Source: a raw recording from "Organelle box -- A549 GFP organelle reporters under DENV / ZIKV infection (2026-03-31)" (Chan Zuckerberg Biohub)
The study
Live A549 human lung adenocarcinoma cells, each well carrying one GFP-tagged organelle marker, were imaged in 3D every 6 hours on an Andor Dragonfly spinning-disk confocal, either uninfected (two replicate wells) or infected with Dengue or Zika virus.

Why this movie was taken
It is one of nine fields from the Zika well D1 for this marker; the collection also has uninfected (A1, B1) and Dengue (C1) fields with the same layout and fixed contrast. Left: GFP-tagged SEC61B, a marker for endoplasmic reticulum, as a maximum projection that may not span the cells' whole depth, with gamma 0.7; the brightest parts can saturate. Right: label-free phase, one plane, reconstructed from brightfield. There are 4 frames, at 0, 6, 12 and 18 h after the first; filming began a few hours after virus was added, dose not given. Scale 0.352 µm per pixel, about 210 µm across each panel. No channel reports which cells are infected. Cells can move, divide or detach unseen between frames, and bleaching, drift and focus are uncorrected. Fields of one well may overlap and are not independent replicates. The field was not chosen for what it shows.

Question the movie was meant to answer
What, if anything, happens to the SEC61B signal and to the cells' shape and number over 18 h in a Zika-infected well, compared with uninfected and Dengue wells?

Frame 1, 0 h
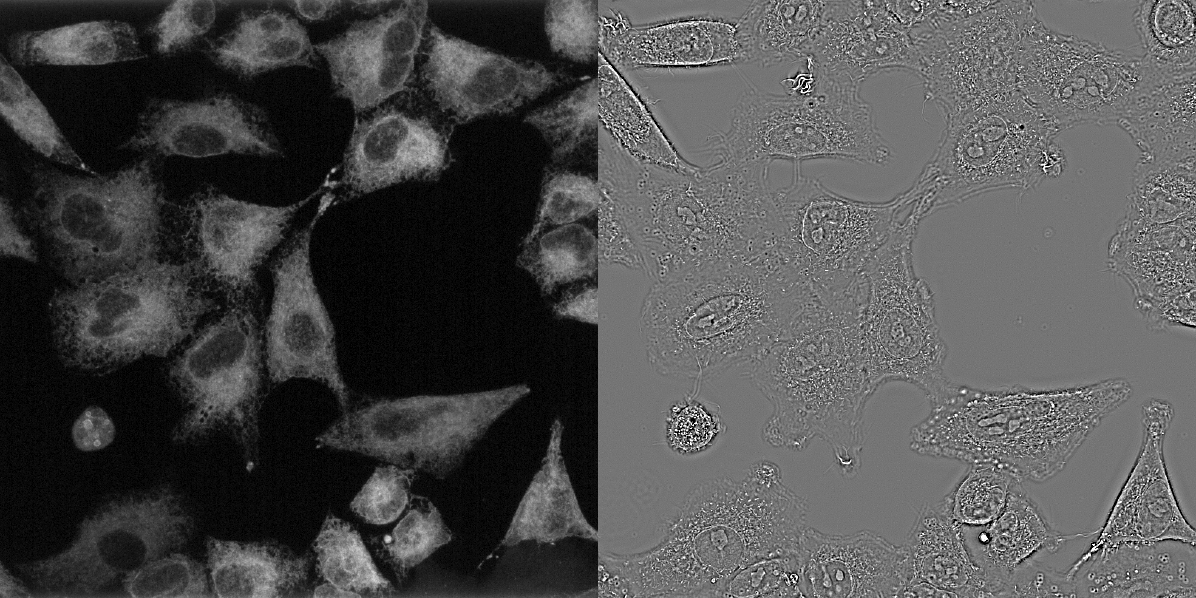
These A549 lung epithelial cells carry GFP on SEC61B, a subunit of the translocon through which ribosomes thread new proteins into the endoplasmic reticulum (ER). The ER is one continuous membrane: it wraps the nucleus as the nuclear envelope, forms dense sheets nearby and thins into a tubular network toward the cell edge. Zika depends on it. In other work, its polyprotein is made at ER membranes, which the virus folds into replication compartments, often gathering ER beside the nucleus and sometimes causing vacuoles and death. The experiment asks whether such remodelling or cell loss appears here over 18 h.

At this point most cells look healthy: spread, attached and in contact in a subconfluent layer, with lacy ER at their margins and signal-poor nuclei. Signal differs between cells, probably through reporter expression and cell thickness. Several cells have brighter ER on one side of the nucleus, which could be ordinary sheets or early viral remodelling; without an infection marker I can't tell. Two small, compact neighbours may be recent daughters of a division. One isolated, rounded cell with blotchy SEC61B and coarse granularity in phase is probably dying, but a single such cell need not reflect infection.

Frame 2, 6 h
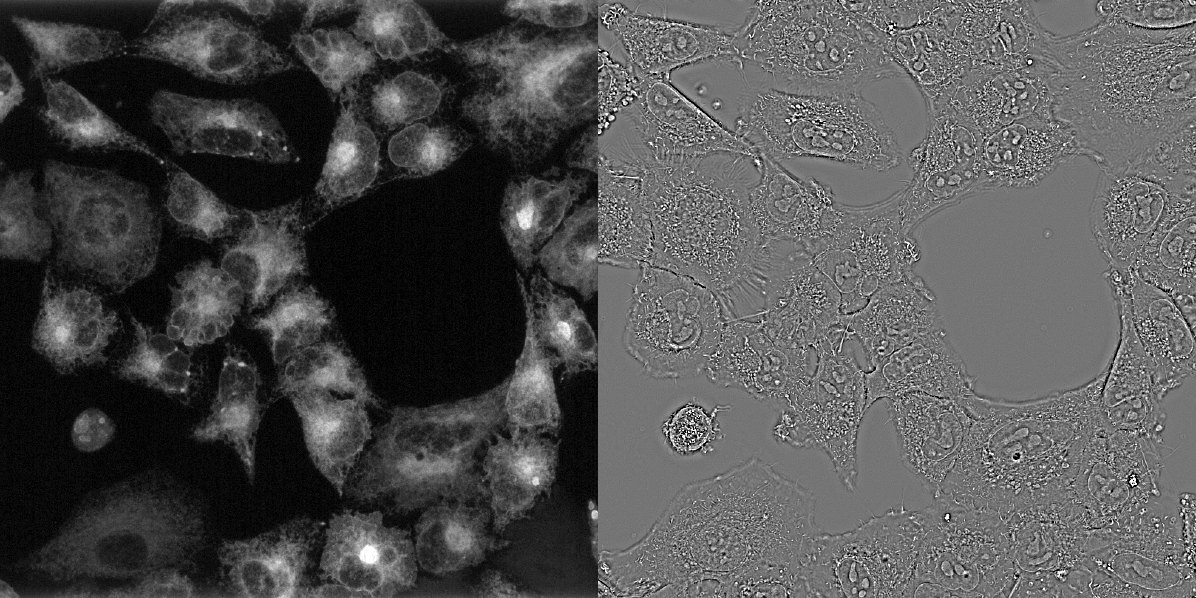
In many cells the ER has gathered into a mass beside the nucleus, while thinner tubules still reach the edge. SEC61B now peaks in one juxtanuclear patch, saturating in a few cells, where at 0 h the signal was more even. This strengthens the case for viral remodelling: in other work on glioblastoma cells carrying tagged Sec61β, Zika packed the central ER into a dense tubular matrix holding viral double-stranded RNA [PMC7708840]. Three uninfected fields carrying the same reporter show one-sided ER at this time but few such concentrated patches, so reporter expression alone is unlikely to explain them. ER stress could still look similar. Several nuclei look indented or lobed around the patch, but lobed nuclei also occur in the uninfected wells, so that shape says little about infection.

The response is uneven. A large, dim cell near the rounded one keeps diffuse ER, perhaps because it is uninfected or at an earlier stage.

The layer has rearranged and looks more crowded, with many smaller cells, through migration, division or both. Most remain attached, with no widespread death. The rounded cell has barely changed, so it was probably already dead or arrested at 0 h.

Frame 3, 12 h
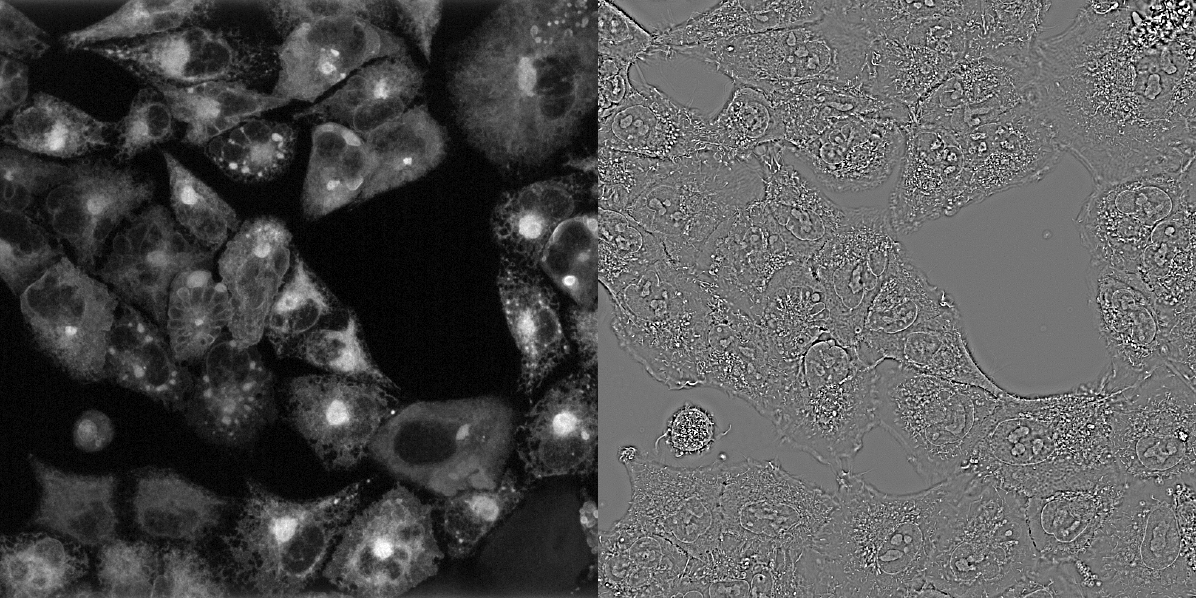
The ER remodelling has advanced from loose gathering to compaction. Many cells now hold a dense, sharply bounded SEC61B mass beside the nucleus, while their outer ER is a sparser, open mesh, often with bright puncta. In a few cells the mass is joined by separate globules 2-3 µm across, so membrane is already collecting at several sites. Live imaging elsewhere saw Zika form scattered ER clusters that grew, merged and moved toward the nucleus, leaving a sparser network, without needing microtubules or actin [PMC10754076]. That fits here. Uninfected fields keep an open network with few masses at this time; a Dengue field has compact masses too, so compaction is not unique to Zika. Phase shows these cells still spread, so the ER is redistributing without general cell shrinkage.

A second pattern appears: a few cells, including one beside the large gap, have smooth SEC61B signal with little visible network and small bright inclusions, some hollow. The dark nucleus argues against much freely diffusing GFP, so the reporter probably remains on finely fragmented or tightly packed membrane.

Two dim cells without compact masses now occupy the large dim cell's place, possibly daughters of a division. The layer remains populated without widespread death; one granular clump at the field's edge may be a dying cell.

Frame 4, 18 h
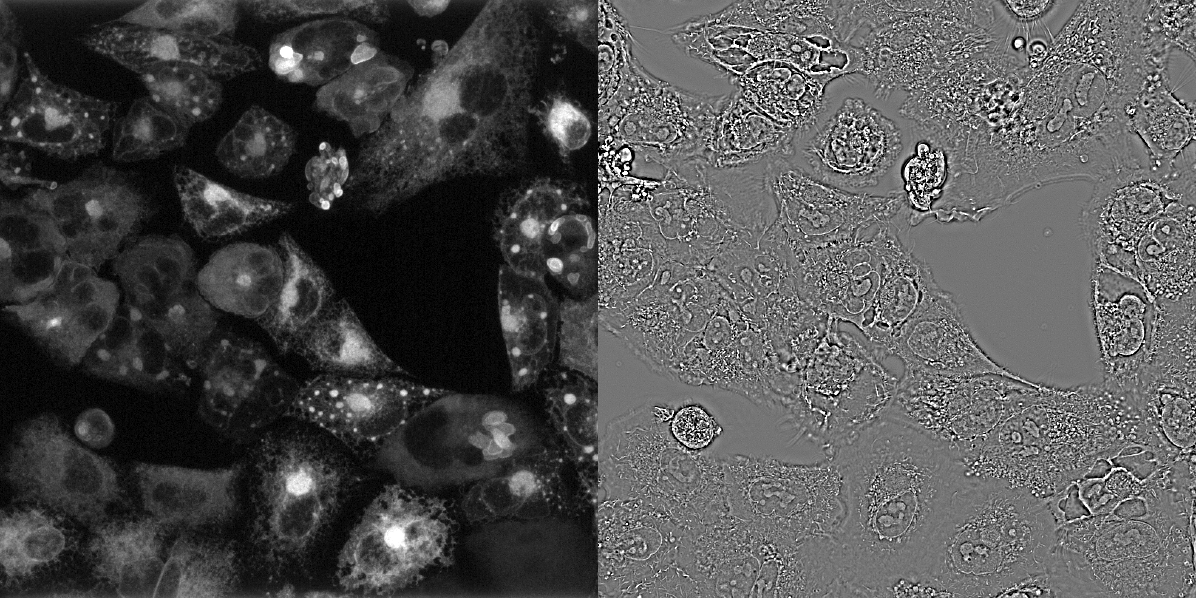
Globules that a few cells held at 12 h are now more widespread, and some cells are failing. In the cell along the far side of the gap, fine peripheral SEC61B puncta have given way to fewer, round globules, the largest 2-3 µm wide, suggesting coalescence or growth. A neighbour with a central mass has filled with similar globules. In the smooth cell beside the gap, one small inclusion has become a cluster of bright-rimmed lobes, probably stacked or whorled membrane. Viral convoluted membrane could explain these bodies, as could organised ER stacked by the tagged reporter, though uninfected cells carrying it rarely show anything similar.

The main change in form is new clear compartments. Phase shows large, sharply bounded, smooth spaces, roughly 8-17 µm long, in at least three cells, including the globule-bearing cell along the gap, where the granular cytoplasm is squeezed around the nucleus. SEC61B is weak inside them. They are probably vacuoles; in other work Zika causes ER-derived vacuoles that lead to paraptosis-like death [PMC6971992]. Cytoplasm pulled back from a thin cell edge could look alike.

At the gap's upper edge, a shrunken, beaded remnant lies near where two smooth cells were; one has probably died, though movement prevents certain matching. Some other cells have retracted or rounded, yet most remain spread. The two dim cells still lack compact masses, so the response stays uneven.

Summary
SEC61B sits in the ER membrane, which A549 cells keep as one network of nuclear envelope, sheets and tubules. In other work, Zika makes its proteins there and folds the membrane into replication compartments.

At 0 h most cells had lacy ER spread around the nucleus. By 6 h many had gathered SEC61B into a juxtanuclear patch. By 12 h these patches were compact, sharply bounded masses, the outer ER was a sparser mesh with puncta, and a few cells already held round globules. A few others had smooth signal with little visible network and small inclusions. By 18 h globules were more widespread, and one smooth cell beside the gap held a cluster of bright-rimmed lobes. At least three cells had gained large clear compartments, probably vacuoles. A shrunken, beaded remnant suggested a recent death, and a few cells had retracted or rounded.

This order, from gathering to compaction, globules and probable vacuoles, fits progressive viral ER remodelling. Some dim cells never formed compact masses.

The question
SEC61B clearly redistributes from a network into juxtanuclear masses, then globules and lobed bodies. Counts of concentrated SEC61B bodies rose from 5 to 24, 40 and 46 over the four time points, and from 10 to 33 in another field of this well. Three uninfected fields stayed at 1-10 with no comparable rise, so the change goes with the infected wells rather than with culture time or the reporter alone. A Dengue field rose from 3 to 35: it too formed bright juxtanuclear masses, but fewer small puncta and globules than the Zika fields by 18 h.

Shape changes late: most cells stay spread, with probable vacuoles, limited retraction and probable death at 18 h. Large clear compartments also appear in a cell of the other Zika field; the Dengue field and one uninfected field examined in phase had only small clusters. The layer is more crowded from 6 h, as in the uninfected fields, so there is no net collapse in number, but migration and division prevent a true count of births and losses.

No marker shows which cells are infected, each virus has one well, and only one or two fields of each infected well were compared. ER stress secondary to infection could contribute.

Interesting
First, the smooth cells may be a distinct ER state, with lobed inclusions made of stacked or whorled membrane. That the state exists is fairly certain; its structure and cause are not. Correlative electron microscopy with NS3 or double-stranded RNA staining would test a viral origin. A strictly monomeric tag would test for reporter artefact, although calnexin with a monomeric tag also stacked ER [PMC2737311].

Second, in the cell along the far side of the gap, fine puncta at 12 h gave way to fewer, larger globules at 18 h. ER-derived bodies may fuse or grow, as Zika's ER clusters do elsewhere [PMC10754076], but six-hour gaps hide the process, so confidence is moderate. Imaging every few minutes, with photobleaching to test continuity with the ER, would help.

Third, the clear compartments at 18 h arise in cells that already hold ER masses or globules. They may be swollen ER on the way to death, or cytoplasm pulled back from a thin edge; I favour vacuoles with moderate confidence. A luminal ER marker, a plasma-membrane dye and a death dye would separate these. Lobed nuclei, by contrast, also occur in uninfected wells and are a weak sign of infection.

